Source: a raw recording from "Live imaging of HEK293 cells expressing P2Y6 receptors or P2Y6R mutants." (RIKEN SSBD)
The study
The authors examine how redox state relates to internalization of P2Y6, a Gq-coupled receptor for UDP. The paper's text and methods were not available.

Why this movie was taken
It is one of a set in which HEK293 cells express single cysteine-to-serine P2Y6 mutants, one field per mutant, inferred to test each mutant's signalling. Here the mutant is C273S; which cells carry it is unknown. No wild-type or empty-vector recording is available. The single channel is inferred to be a cytosolic calcium dye, brighter with more calcium (probably Fura-2 at 340 nm, not a ratio); it does not label the receptor. Left: fluorescence, fixed contrast, gamma 0.75. Right: smoothed, background-subtracted dF/F against frames 8-17: dark grey no change; red, orange, yellow, white increasing; blue, light blue decreasing; black masked. There is no bleaching or motion correction, so dye fading reads blue and movement gives paired red and blue edges. Frames are 10 s apart, 0 to 60 min; scale unknown. Inferred, not recorded: UDP at about 3 min (frames 18-19), calibration reagents near 5.5-6 and 9-9.5 min (typically an ionophore, then a chelator). Changes after about 5.5 min cannot be attributed to UDP.

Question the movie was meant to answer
Does the dye signal change after UDP in cells expressing C273S, when and in which cells, and how does it behave during the presumed calibration?

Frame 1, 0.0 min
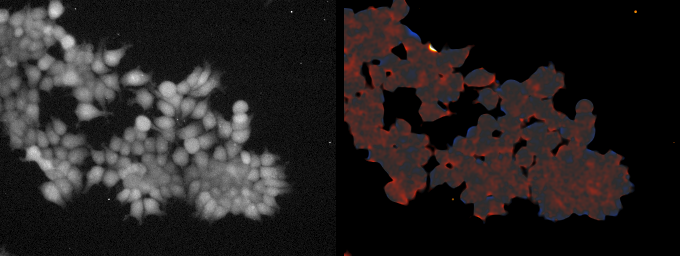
These HEK293 cells carry a P2Y6 receptor in which cysteine 273 is replaced by serine, although which cells express it is unknown. Normally, UDP binding to P2Y6 activates Gq and phospholipase Cβ, which makes IP3; IP3 opens channels in the endoplasmic reticulum and calcium floods the cytosol within seconds. Store-operated entry can prolong the rise, while SERCA and plasma-membrane pumps restore rest. By analogy with related P2Y receptors, C273 may help form an extracellular disulfide that shapes the ligand-binding face, so its loss could weaken UDP signalling; this is a guess. UDP will test whether the mutant still couples to calcium.

No agonist should be present yet, and the cells look to be at rest: they sit in adherent clusters, many with tapered processes, and retain dye throughout. Rounded cells look brighter, probably because they are thicker or more loaded, since one wavelength cannot separate these from higher calcium. The dye signal is about 2% above the later reference in most cells, more likely from subsequent dye fading or settling than from a shared calcium rise. The one strong increase, at a cluster margin, is a particle floating past the cells, not a cell responding.

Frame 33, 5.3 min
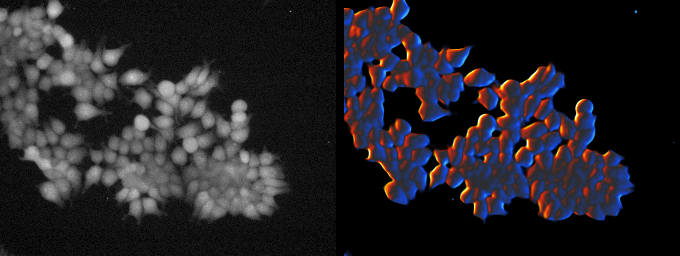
Most cells show no clear calcium rise after the presumed UDP addition, so C273S does not drive a population-wide response. Four cells clearly brighten, one after another. Two neighbours in the lower left-hand cluster rise together at 3.0 min, by about 30% and 13%; one cell inside the large compact cluster follows at 3.2 min (32%), and a small cell in the upper-left cluster peaks at 3.5 min (35%). All are back near baseline by about 4.0 min, as expected if SERCA and plasma-membrane pumps clear a short release without sustained entry. The upper-left cell then rises again, by about 25%, at 5.2-5.3 min. Repeated release suggests IP3-driven oscillation in that cell, but it may also have risen faintly near 1.3 min, before UDP, so spontaneous activity is a real alternative.

The responders may be the few cells with enough working mutant receptor, or cells using endogenous P2Y receptors. Loss of signalling, poor surface delivery and sparse expression all remain possible reasons for the silence elsewhere, and a very brief spike could be missed.

The other cells dim by about 1% per minute, starting before UDP, which supports dye fading. At 5.3 min every cell gains signal on one flank and loses it on the opposite one: the field has shifted, so this is not calcium.

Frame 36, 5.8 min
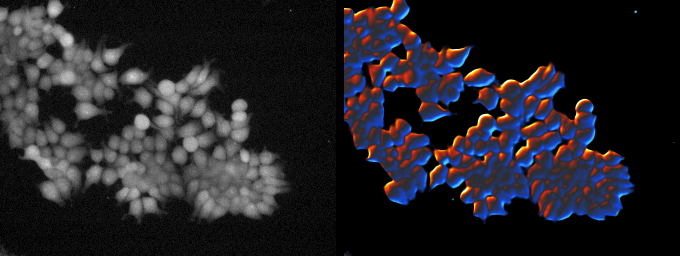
The cells still show no shared calcium rise: their interiors stay near or slightly below baseline, and no cell brightens as a whole. The gain on one flank and loss on the opposite one changes direction in every cell together within 10 s, then holds nearly steady. HEK293 cells do not crawl or change shape in unison that fast, so the dish or focus was probably nudged, perhaps during reagent addition. Cell outlines and dye retention look unchanged, giving no sign of membrane damage, although displacement could hide small calcium changes.

If an ionophore has been added, it has not visibly loaded the cytosol by 5.8 min. Such a compound carries calcium across membranes without receptor, Gq or IP3, so it should also raise calcium in cells that ignored UDP. Until that happens, the dye's ability to report a large rise in the silent cells remains untested, and their silence cannot yet be pinned on C273S.

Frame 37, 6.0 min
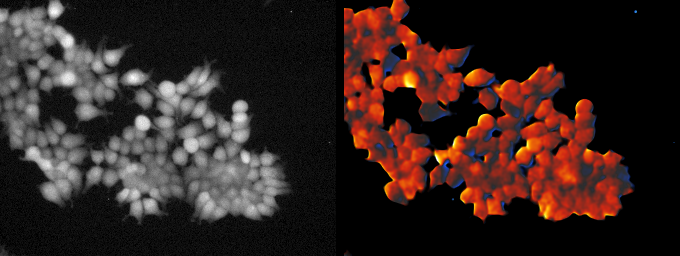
Calcium now appears to rise in the cytosol of nearly all the cells, within about 10 s. Whole cell interiors go from baseline to about 20% above it in every cluster. The field slips back towards its starting position in the same 10 s, but a shift would give paired gains and losses, not gain across whole cells.

This is what the presumed ionophore should do: it carries calcium in across the plasma membrane and out of the endoplasmic reticulum without P2Y6, Gq or IP3, and emptied stores can add store-operated entry. The rise is uneven, strongest in one upper-left cell and a few cells in and near the compact cluster, while some neighbours barely change. Cells probably differ in ionophore uptake, pumping or dye loading; such unevenness argues against a simple lamp or focus change.

Most cells that ignored UDP therefore carry dye able to report a rise, so dye failure is a less likely reason for their silence. That still does not separate faulty C273S signalling from absent receptor.

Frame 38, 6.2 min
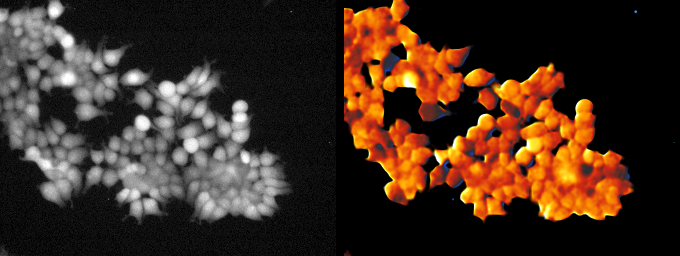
Calcium keeps climbing in nearly every cell, so entry and store leak still outrun removal by plasma-membrane and SERCA pumps. Whole interiors gain signal within another 10 s while cell outlines hold, and most cells that lagged at 6.0 min now rise clearly: their difference was largely one of delay or rate. Such a shared, continuing climb fits an ionophore gradually entering membranes. SERCA probably cannot refill the endoplasmic reticulum effectively while the ionophore makes it leaky.

The early leaders stay ahead, including a rounded cell beside the compact cluster and a group near that cluster's centre. Strong gain at the centre argues against poor reagent access to crowded cells as the main cause of unevenness. One cell inside the cluster still sits near baseline, with a few weak responders elsewhere; they may pump harder, or hold dye that is poorly responsive or already near saturation. For those cells, silence after UDP remains uninterpretable. No plateau is visible yet, so the dye's maximum is still unknown.

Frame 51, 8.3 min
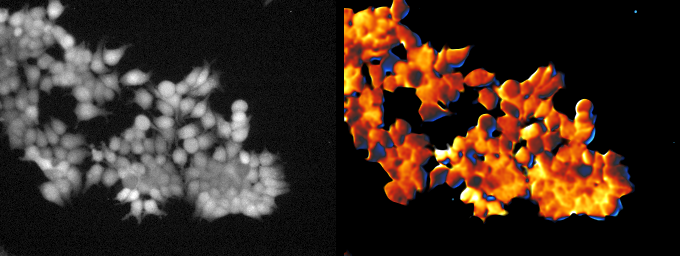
The shared calcium climb levels off by about 6.3 min, holds near 45% above baseline to about 7.0 min and then gives way to an uneven decline, so removal now outpaces entry in most cells. Most remain well above baseline at 8.3 min, about 30% up, consistent with an ionophore still holding calcium high. The whole-field flank pattern at 6.5 min is brief displacement.

Several early leaders fall fastest: the upper-left cell drops from over 60% above baseline to almost none of its gain over about 1.5 min, and the bright rounded cells beside the compact cluster also dim. Strong early loading may recruit plasma-membrane pumps and mitochondria sooner; dye loss through a damaged membrane, swelling or a change in cell height could also dim them. Other early leaders stay high, so early rise alone does not decide the fall. Cells at the lower cluster margins peak later, near 7.5 min, and the compact cluster's lower rim now outshines its centre.

The peak may approach dye saturation, but fading and possible leakage make it an unsafe maximum. The persistently dim cell inside the compact cluster still shows no rise, and neither does one oval cell in the upper-left cluster.

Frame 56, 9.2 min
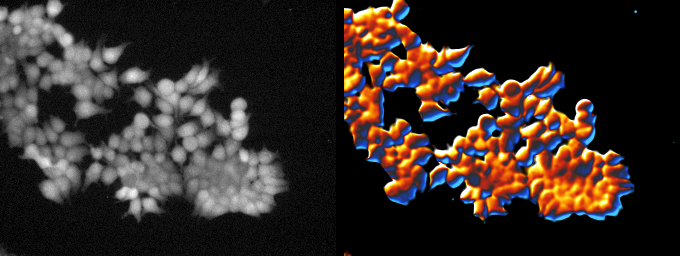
Calcium is still raised in most cells but is steadily draining: by 9.0 min the typical cell has lost about half of its gain. An ionophore still carrying calcium in, increasingly offset by plasma-membrane pumps, would give this. Dye fading alone is unlikely, because the signal falls by about 7% per minute, against about 1% per minute before UDP; extra dye leak could still add to it. A few cells, including one low in the neighbouring cluster, sit near baseline.

From about 8.8 min, every cell begins to gain on its upper flank and lose on its lower one, strongly by 9.2 min, so the field has shifted again. A similar shift preceded the calcium climb at 6.0 min, so this may be handling for the presumed chelator. A chelator should lower outside calcium and let the ionophore drain the cytosol, but no shared collapse of cell interiors is visible yet. The displacement now hides small single-cell changes.

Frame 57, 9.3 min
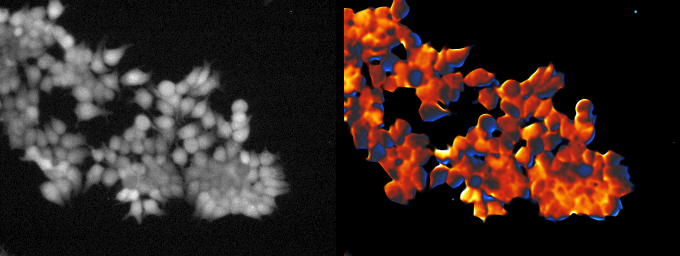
Calcium still appears raised in most cells, with no shared collapse: as the displacement largely relaxes within 10 s, the interiors of the compact cluster, its neighbour and the left-hand clusters are again readable and sit modestly above baseline, typically by about 20%. The change in flank pattern is therefore mechanical, not a calcium event. Cells low in the neighbouring cluster remain among the strongest, though some upper edges still carry displacement.

If a chelator has just gone in, its effect has not clearly reached the cytosol. It must first mix and bind outside calcium; only then can ionophore and plasma-membrane pumps drain the cells. A slight dimming is possible but cannot be separated from the relaxing shift.

Scattered single cells stay below baseline among brighter neighbours. They are not early chelator responders: the one in the upper-left cluster led the ionophore rise and has lost its gain gradually since 7 min, by calcium removal or dye loss, whereas the one in the compact cluster never brightened.

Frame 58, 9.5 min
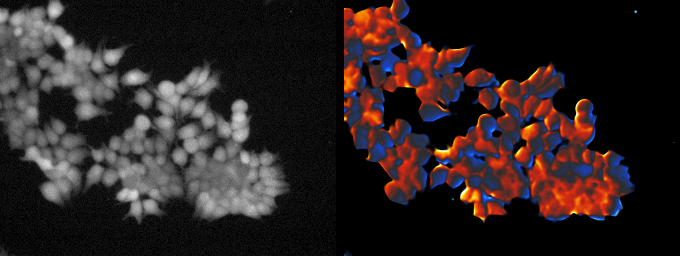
Calcium now appears to start falling in the cytosol of nearly all the cells. Within 10 s, whole interiors lose signal in every cluster while outlines and flank patterns hold almost still, so displacement cannot explain this drop. It is also much faster than the slow decline before 9 min, so fading or gradual dye leak is an unlikely cause.

This fits the presumed chelator: once outside calcium is bound, the ionophore lets calcium run out of the cells, helped by plasma-membrane pumps, with no receptor involved. The slight dimming suspected at 9.3 min may have been its beginning.

Cells that were only just above baseline, in the upper compact cluster and the left of its neighbour, now dip below it, whereas the lower compact cluster dims but stays raised. Starting level explains much of this difference. Falling below baseline need not mean calcium below rest, because dye has also been lost. The minimum is not yet reached.

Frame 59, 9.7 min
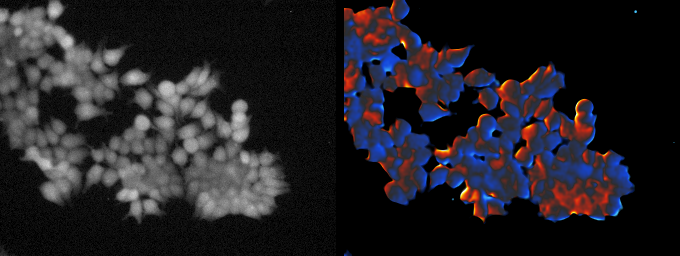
Calcium keeps draining from the cytosol across the population, so removal still outruns entry. Over another 10 s, whole interiors lose signal in every cluster while their outlines and edge patterns hold, and most cells in the neighbouring cluster and upper compact cluster now lie below their own baselines. This fits a chelator binding outside calcium, so that the ionophore now carries calcium outward alongside the plasma-membrane pumps.

The lower compact cluster, part of the upper-left cluster and one cell in the neighbouring cluster stay raised, but they dim too. They were among the higher cells at 9.5 min, so starting level still explains most of the difference, though slower draining may add to it. One already low cell in the upper compact cluster barely changes; it probably holds little calcium-responsive dye.

A fall after the earlier rise shows that most UDP-silent cells keep dye that reports calcium both ways. The silence therefore probably lies upstream, in receptor expression or coupling. No floor is visible yet.

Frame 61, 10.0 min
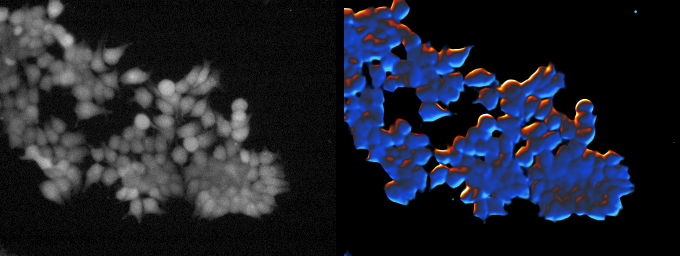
The cytosol of nearly every cell has now lost the calcium gained with the presumed ionophore, and the clusters converge on a similar state, typically about 14% below their own baselines. Most remaining raised interiors fade by 9.8 min, and by 10.0 min the lower compact cluster and the upper-left cluster keep only small raised patches. With outside calcium presumably chelated, the ionophore would let cytosolic and stored calcium run out together, so cells that began higher would simply take longer to arrive.

The neighbouring cluster and the compact cluster still fall side by side, each by about 5% of baseline over the last 10 s. That is less than half the pace at 9.5-9.7 min, so draining is slowing everywhere, but no cluster has reached a floor. Being below baseline could mean calcium under its resting level, dye loss, or both.

The upper-flank gain and lower-flank loss strengthen in all cells by 10.0 min, so another small field shift explains the bright rims. Cell outlines persist, giving no sign of widespread rounding or detachment.

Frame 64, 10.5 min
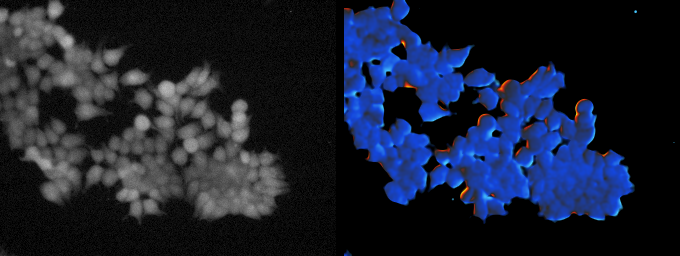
Almost all raised cells have now drained, leaving the population about 23% below its own baseline and close to a common floor; one small cell in the upper-left cluster still sits at its baseline. The lower compact cluster loses its remaining raised patches mostly by 10.2 min, before the upper-flank pattern relaxes at 10.3 min, so this is probably calcium leaving, although displacement may have exaggerated some patches. Between 10.3 and 10.5 min cell interiors dim only slightly. Such slowing is expected as cytosol and leaky stores approach the low outside calcium presumably set by the chelator: the gradient driving efflux through the ionophore shrinks.

The upper-left cell that led the ionophore rise and then lost it settles at much the same level as the others. Losing over a third of its dye should have left it far lower, so its early fall was probably mostly calcium removal.

The rounded cells still look brighter than their flat neighbours in raw fluorescence even after draining, which supports thickness or heavier dye loading, rather than high resting calcium, as the reason they stood out from the start. Cells stay attached with their outlines intact. None of this bears on C273S coupling itself.

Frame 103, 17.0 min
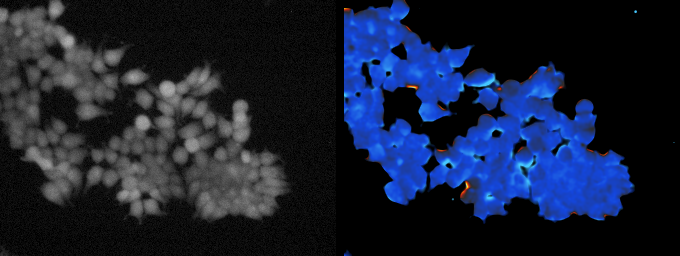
The cells settle into a calcium-depleted state with no rebound. The compact cluster finishes most of its fall by about 11.5 min, and after that all clusters dim only slowly to 17.0 min, by under 1% per minute. The slowing fits an ionophore and chelator leaving little calcium gradient, with no outside calcium to refill stores or feed store-operated entry. Because the slow remainder matches the fading seen before UDP, it is probably mostly bleaching and dye leak.

One small cell in the upper-left cluster is the exception: it holds its signal until about 11.5 min, then falls to about 30% below baseline by 15 min. It probably drained late or lost its dye.

Several rounded cells stay closer to baseline than their flat neighbours, but they already did when draining stopped. They therefore probably lost less calcium-dependent signal, rather than leaking less dye since.

The shared flank pattern relaxes by 11.7 min, but local edge changes persist or grow, at the junction between the two lower clusters and at one lower-margin cell. These suggest slow cell rearrangement; calcium chelation can loosen cadherin contacts, though no cluster breaks apart. Most cells keep dye and outline, arguing against widespread lysis. C273S coupling is not tested here.

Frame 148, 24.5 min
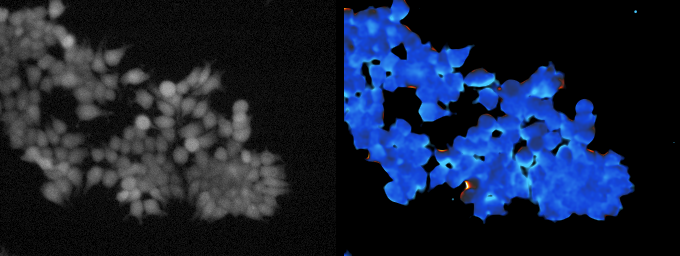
The cells stay calcium-depleted, with no rebound or oscillation in any cluster; the dye signal only sinks a little further, gradually from 17.0 to 24.5 min. A calcium floor reached earlier would explain this: with the chelator presumably holding outside calcium low and the ionophore keeping stores leaky, cells have no source from which to recover. The remaining drift, about 1% per minute, matches the fading before UDP, so it is probably bleaching and dye leak, and this signal is an unsafe calibration minimum.

All clusters share the loss nearly equally. A few isolated rounded cells lose a little less than the rest, but other rounded or bright cells do not, so the contrast is weak evidence that dye leak scales with membrane per volume.

The lower-margin cell's edge gain grows, while deeper inside it stays near or slightly above baseline, so it has probably rounded or shifted locally. The junction between the two lower clusters opens no further, and nearly all cells remain attached, so chelation has not visibly dismantled their contacts.

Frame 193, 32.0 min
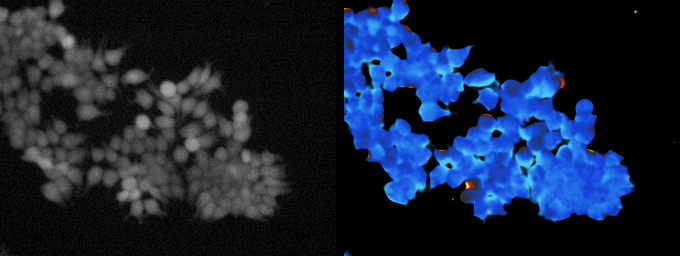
The cells remain calcium-depleted and show no recovery, oscillation or fresh transient from 24.5 to 32.0 min. Their dye signal only drifts down a little further, gradually and without a step. With outside calcium presumably still chelated and stores leaky, little calcium should be left to lose, so this drift is probably dye leak, extrusion and bleaching rather than further draining.

The added loss is shared by every cluster, about 4-5% of the starting signal in each. The few rounded cells that stood out also dim, by 2-4%, hardly less than their neighbours. Such even loss fits bleaching, with any difference in dye leak or export between cells playing a small part.

Edge gains persist at the lower-margin cell and at the tip of the upper-right group, where cells have probably shifted slightly. The junction between the two lower clusters stays much as it was, and cells keep their attachment and most of their dye, so prolonged calcium depletion has caused no visible mass lysis or dispersal.

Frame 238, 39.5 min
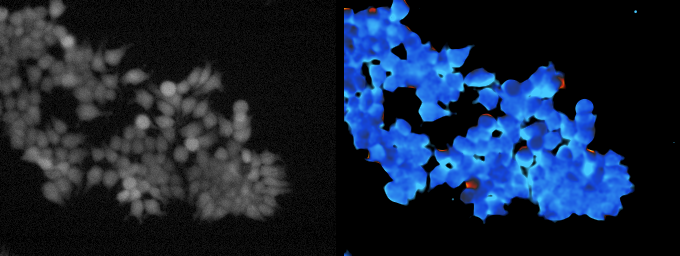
One cell in the upper compact cluster has probably lost much of its dye through a failing membrane. Between 35.7 and 37.0 min its signal drops sharply, from about two thirds to about a third of its starting level, and then stays low through 39.5 min. It is the same cell that never brightened with the presumed ionophore, so it did hold dye until now, but dye that could not report a rise. It may have been compromised already, with its dye near saturation or trapped in compartments. A calcium fall is an unlikely cause, since these cells were already near a calcium floor, and bleaching would not single out one cell so abruptly; detachment or a sudden change in height remains possible without a membrane-integrity marker. One neighbour and one cell near the cluster's centre gain a few percent over the next minutes, too slowly for a calcium transient, so cells are probably resettling.

The other cells stay calcium-depleted, with no recovery or transient. Their slight further dimming fits continued dye leak and bleaching. The lower-margin cell's edge gain falls by about a third between 32 and 34 min and more slowly after, while its interior holds steady, so it has probably shifted rather than lost dye. Cluster contacts and outlines otherwise persist, so this looks like an isolated failure, not spreading lysis. It says nothing about C273S coupling.

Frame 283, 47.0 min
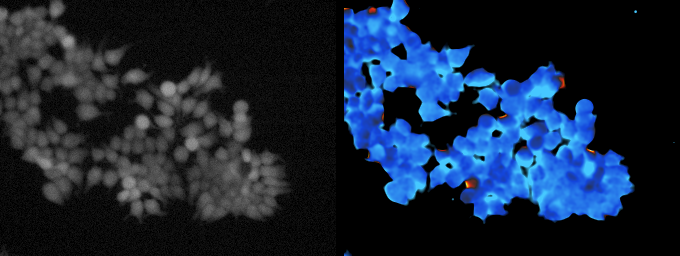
The cells stay calcium-depleted from 39.5 to 47.0 min, with no recovery or transient. Cluster interiors change little and without any step, as expected if the ionophore and chelator still prevent refilling; any slight further loss is probably dye leak and bleaching.

Individual cells still move slightly. The lower-margin cell regains a strong signal at its outer edge, mostly by 43 min, while its interior holds steady near or slightly above baseline, so it has probably shifted or extended rather than taken up calcium. At the upper margin of the neighbouring cluster, the rim gain on one rounded cell fades while a sliver grows beside it from about 43 min. Because these edges change independently, local cell movement explains them better than a field shift.

The suspected leaky cell in the compact cluster stays dim, and no neighbour clearly follows it, so its failure remains isolated.

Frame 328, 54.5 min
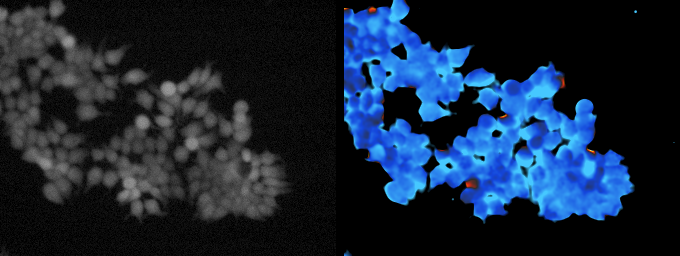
The cells remain calcium-depleted from 47.0 to 54.5 min, with no recovery, oscillation or transient. Their dye signal sinks only slightly further, gradually and in all clusters, as expected if ionophore and chelator leave no calcium to refill the stores and dye slowly leaks or bleaches. Because the signal is still drifting about 45 min after the presumed chelator, even these late values cannot serve as a true calcium minimum.

The lower-margin cell again loses much of its edge gain, in small steps rather than suddenly. With its earlier fading and return, this fits slow local repositioning or a change in thickness better than calcium uptake; dye loss may add to it. Other edge gains largely persist, so most cells hold their positions.

The suspected leaky cell stays dim and no neighbour follows it. Most cells thus keep dye and attachment despite prolonged depletion, but this adds nothing about C273S coupling.

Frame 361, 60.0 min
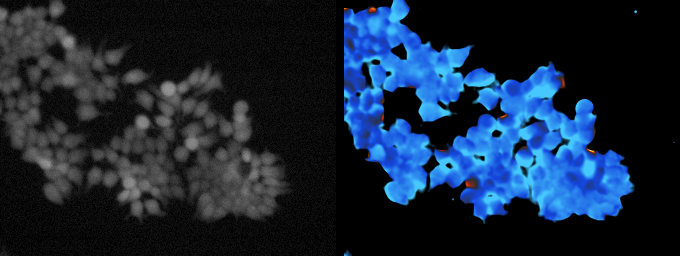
The cells end the recording still calcium-depleted: from 54.5 to 60.0 min no cluster recovers, oscillates or fires a transient, and interiors barely change. With outside calcium presumably chelated and stores leaky, the cells have nothing to refill from. The lower-margin cell's edge gain fades a little further, and a few edges of the left-hand cluster vary slightly, probably through small shifts rather than calcium. The suspected leaky cell stays dim without followers, and the clusters keep their contacts and most of their dye.

Across the whole movie, only four cells rose briefly after the presumed UDP, one of them twice, whereas nearly all rose with the presumed ionophore and fell after the presumed chelator. Most silent cells could therefore report calcium, which points to missing or weak receptor signalling. Without wild-type, empty-vector or surface-expression data, this cannot separate a C273S coupling defect from poor delivery or sparse expression, nor show that the four responses came from the mutant.

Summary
In HEK293 cells, UDP-bound P2Y6 normally works through Gq, phospholipase Cβ and IP3 to release calcium from the endoplasmic reticulum, and pumps then clear it. Here most cells stayed quiet after the presumed UDP at about 3 min. Only four cells clearly brightened, one after another between 3.0 and 3.5 min, and all were back near baseline by about 4.0 min; one rose again at 5.2-5.3 min. At 6.0 min nearly all cells began a shared rise, level by 6.3 min at about 45% above baseline and half lost by 9.0 min. This fits an ionophore carrying calcium across membranes without the receptor, increasingly offset by removal. From 9.5 min the cells lost signal faster together, and by 10.5 min nearly all lay below baseline. This fits a chelator removing outside calcium so that the ionophore drains cytosol and stores. No cluster recovered by 60 min. The slow further dimming, at first about 1% per minute as before UDP, is probably bleaching and dye leak. Most cells stayed attached, although one probably lost its dye between 35.7 and 37.0 min.

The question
Partly answered. After the presumed UDP, the dye signal rose clearly in four cells, by about 13-35%: two neighbours in the lower left-hand cluster (3.0 min), one in the compact cluster (3.2 min) and one in the upper-left cluster (3.5 min, again at 5.3 min). There was no population response, though 10 s sampling could miss brief spikes. Nearly all cells then rose (6.0-6.3 min) and fell (slowly from 7 min, sharply at 9.5-10.5 min) during the presumed calibration, so most silent cells held calcium-responsive dye. The movie cannot say whether C273S abolishes coupling: expression, surface delivery, wild-type and empty-vector responses are missing, and the four responses may be spontaneous or endogenous. Continued drift and possible dye loss make the calibration limits unsafe.

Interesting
1. One small upper-left cell rose twice, at 3.5 and 5.3 min, and perhaps faintly near 1.3 min, before UDP. This may be IP3 oscillation from a working receptor or spontaneous activity; the two rises are clear although the second overlaps a field shift, the cause is unknown. Test with a longer pre-UDP baseline, receptor tagging, a P2Y6 antagonist and empty-vector cells.

2. One cell inside the compact cluster stayed near or below baseline through the shared rise, and the same cell abruptly lost most of its remaining signal at 35.7-37.0 min. It held dye that could not report a rise, so it may have been compromised, saturated or compartmentalized from the start. An oval upper-left cell also failed to rise but fell strongly with the presumed chelator, as if its calcium was already high. Non-response is clear; cause unknown. Test with propidium iodide and ratiometric imaging.

3. One upper-left cell led the presumed ionophore rise, lost nearly all of it by 8.3 min and was below baseline by 8.8 min, while most neighbours stayed high. Its later floor was ordinary, which argues against large dye loss and for faster calcium removal; moderate confidence. Test by blocking plasma-membrane pumps and mitochondrial uptake with ratiometric imaging.

